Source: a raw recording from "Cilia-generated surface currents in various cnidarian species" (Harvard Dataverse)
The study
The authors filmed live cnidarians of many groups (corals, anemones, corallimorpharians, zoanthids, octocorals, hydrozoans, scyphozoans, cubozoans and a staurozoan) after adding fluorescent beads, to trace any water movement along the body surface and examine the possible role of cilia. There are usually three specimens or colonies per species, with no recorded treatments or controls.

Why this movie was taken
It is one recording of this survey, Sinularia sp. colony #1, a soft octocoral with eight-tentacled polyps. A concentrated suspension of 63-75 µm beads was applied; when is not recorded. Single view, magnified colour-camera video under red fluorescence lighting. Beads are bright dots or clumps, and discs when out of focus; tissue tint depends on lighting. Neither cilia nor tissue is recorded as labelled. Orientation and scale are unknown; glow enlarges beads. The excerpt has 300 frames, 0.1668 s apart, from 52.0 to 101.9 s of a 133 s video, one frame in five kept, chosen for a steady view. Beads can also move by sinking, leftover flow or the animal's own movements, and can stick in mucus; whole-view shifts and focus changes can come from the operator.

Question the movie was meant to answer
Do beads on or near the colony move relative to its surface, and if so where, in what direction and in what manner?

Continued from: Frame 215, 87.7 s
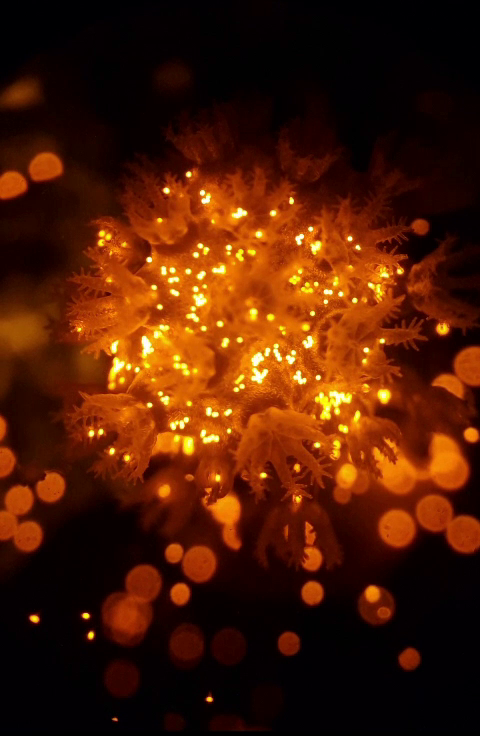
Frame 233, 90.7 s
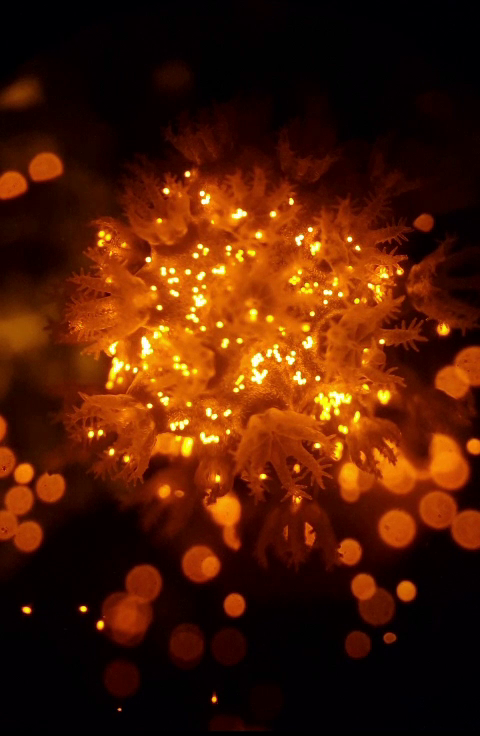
The right-hand polyp continues its slow handling: the tentacle beside the two oral-side beads stays rolled, and those beads begin to dim at its edge, while the one that had unfolded extends fully again below it. The beads are probably being covered by tissue, though whether the polyp is feeding or clearing them cannot be told.

The stream keeps sliding under the colony, faster with distance from the lowest polyp. The bead screened by that crown moves right, rises slightly and emerges past the tentacle tips with only its trailing edge still notched by pinnules, so the crown did not hold it. The bead just below, level with it at the start, pulls ahead, and a third farther out travels nearly twice as far. This favours tissue drag on leftover or externally driven flow over cilia pushing fastest at the surface, though depths remain unknown.

Not everything follows the stream. A small bead beneath the lower-left crowns moves down and slightly left, probably sinking in slower water, while the three sharp beads at lower left still rise and spread apart. At the lower right, the disc behind the dim crown is almost clear of it as the smaller bead beside it keeps descending. Coenenchyme beads still creep outward at the left.

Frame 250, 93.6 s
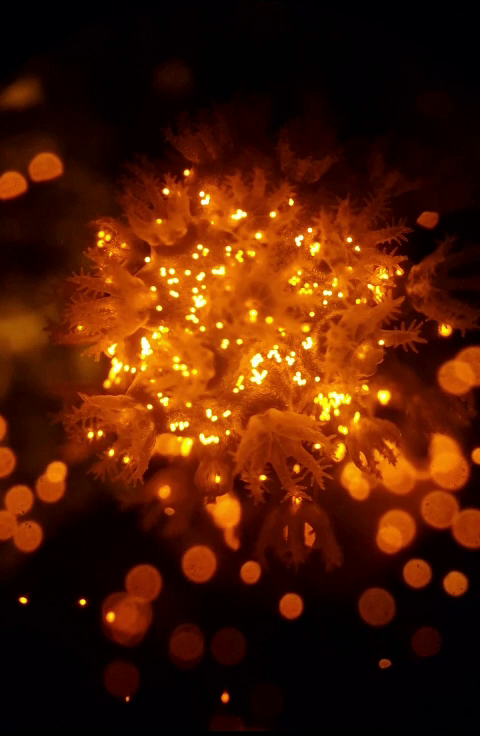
The right-hand polyp covers its beads. Over about half a second near 91 s the two beads at its oral side lose their sharp outlines and show only as a diffuse glow through the folded tentacle tissue. The neighbouring tentacle, which had reopened, then folds inward a second time (92.5-92.9 s). Repeated folding over held particles resembles prey handling, but clearing is equally possible and no bead is seen entering the mouth.

The water beneath the colony keeps moving as a steady sheared stream, and the lowest crown has let its screened bead go intact. That bead continues right and slightly up at an even pace, with no sign of sticking or being pulled back. Beads farther from this crown again travel farther, the dim outermost one nearly twice as far. Drag from the colony explains this well, but the outermost bead may lie at another depth, where water could simply move faster. A small bead moves down and slightly left across that bead's path, probably sinking.

A spot brightens among the left-hand polyp's tentacles, where the bead that slid to a tentacle tip was last seen, so it is probably that bead showing through a gap. Coenenchyme beads keep creeping outward at the left.

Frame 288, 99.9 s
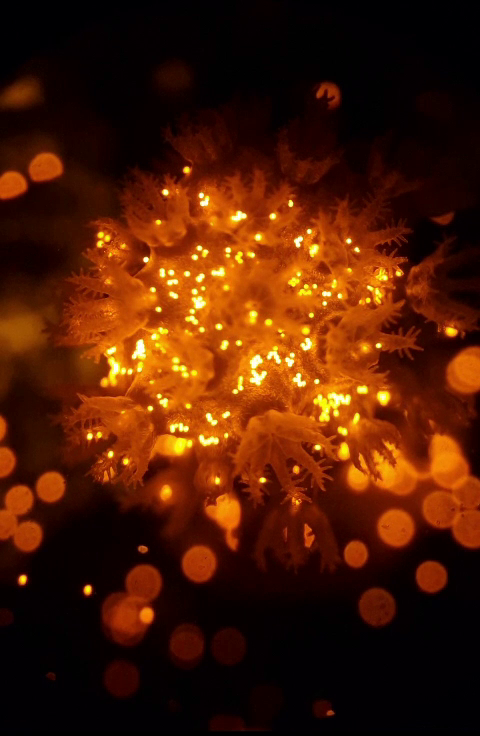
The right-hand polyp keeps one tentacle rolled over the two covered beads while its twice-folded neighbour gradually opens out again below. Beads stay hidden beneath the fold for the whole interval, so this polyp retains particles that other crowns let pass, though swallowing is not shown. Near 97 s the central polyp also shifts some tissue, probably a tentacle, opening a dark gap beside its crown.

The deeper stream keeps bending around the colony, and one bead makes the turn behind the lowest crown. It moves almost level as the tentacle tips notch its outline, then climbs increasingly as it passes the far tips and comes out whole, at an even pace. A bead farther out makes the same turn and travels about a third farther, again fitting tissue drag on leftover or externally driven flow, though depth could contribute.

Another bead has slid behind the lower-left crown and shows only in fragments. Above the upper polyps, a new bead drifts right and up behind tentacle tips, so that outward stream had not stopped. Well below, a bead moving right meets one moving left and down, so opposing layers persist. The left-hand polyp's spot is hidden again, leaving its fate open. Left-edge coenenchyme beads move outward by about a third of a bead width.

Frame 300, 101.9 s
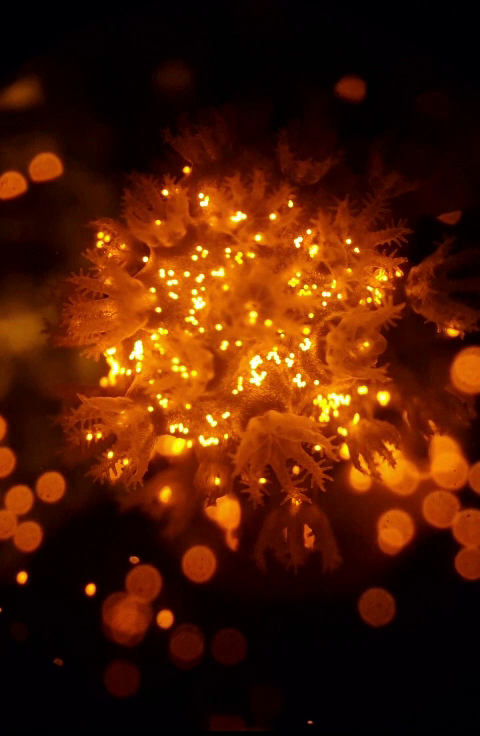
The right-hand polyp now folds a third tentacle inward, continuing the activity it began earlier beside this one. The tentacle starts extended with its pinnules spread, shortens sharply near 100.1 s and finishes rolling within about a second, then stays bent with a smooth, rounded outer edge. A bead that had been resting near its base moves with it toward the polyp's centre, where two others already lie under folded tissue, though ingestion is not seen.

Neighbouring crowns stay open, so this is a local response rather than colony withdrawal. Contraction of muscle on the tentacle's oral side, coordinated by the nerve net, would probably produce it. Octocorals can fold single tentacles to the mouth when feeding; bead contact could be the trigger, but beads had rested here long before, so spontaneous activity or spread of the response from its neighbours is also possible.

The stream continues without a matching surge: two beads on its rising side climb evenly, and the one above the colony emerges whole from behind tentacle tips. The fold therefore does not explain that flow. Most coenenchyme beads stay put over these 2 s, with slight outward creep at the left.

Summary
The colony consists of eight-tentacled polyps sharing a fleshy coenenchyme. Most crowns stayed open in moving water from 52.0 to 101.9 s. A deeper stream carried beads right and down below the colony, then turned upward on its right side (clearest from 68.5 to 83 s). Another drifted up and right above it, while sharper beads crept left, down or apart. From about 78 s, beads nearest the crowns usually travelled least. Crowns screened beads passing behind them, and several were followed out.

Polyps were active in bursts. A tentacle low on the colony folded at 68.5-69.0 s and partly reopened. One right-hand polyp then folded a tentacle near 83.0 s, the next at 84.9-85.0 s, that one again at 92.5-92.9 s, and a third at 100-101 s. Two beads became covered by its folded tissue from about 91 s; ingestion was not seen. The stream showed no matching surge.

On the surface, most coenenchyme beads moved only with the tissue, but those toward the left, lower-left and right edges slid slowly, mainly outward, and some gathered into clumps.

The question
Yes, in two ways. Free beads move past the colony: right and down below it, rising on its right (61.3, 74.0 and 85.2 s), and right and up above it (74.0 and 101.9 s). This motion is smooth and layered. Several beads drift left, sharpen or shrink, then blur again and turn right, as if passing from one layer to another. Beads at similar blur still run faster farther from the lowest crown, as tissue drag would give; the most blurred are often slowest, so depth contributes. Speed shows no clear fall over 50 s, which gives no support to a quickly fading leftover flow; convection or another steady driver is possible.

Beads on the colony also move relative to it. Of 156 beads followed to near the end, about a third departed from the common motion by more than half a bead width, and 32 by more than one. Twenty-two of 31 such movers within the colony outline went outward, though toward different sides. The fastest, at the lower left, travelled about three bead widths past the tissue. A bead on the left-hand polyp slid about four bead widths along a tentacle toward its tip between 52.0 and 68.5 s. Differing directions argue against one current pushing them all. Sliding down a domed surface, mucus and cilia cannot be separated here.

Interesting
One polyp folded tentacles repeatedly over beads while its neighbours stayed open (83-102 s). I am confident of the folds, not of their cause: local feeding, cleaning or spontaneous activity. Touching single tentacles with clean beads, food-coated beads or nothing would separate these.

Surface beads creep outward and pack together. In colony #3 of the same survey, beads followed the same way almost all held their place (4 of 120 moved more than one bead width), so the creep is not an artefact of following them, and may depend on slope or on open polyps. I am confident of the movement, not of its driver. Repeating it with cilia arrested, or with the colony tilted, would test cilia against gravity.

The colony shifts steadily down and slightly left, by nearly two bead widths over 50 s, while discs at the left stay fixed, so the camera did not move. Slow bending, a change in water content or passive yielding could cause it. Tracking tissue landmarks with flow on and off, and in relaxed colonies, would test this.

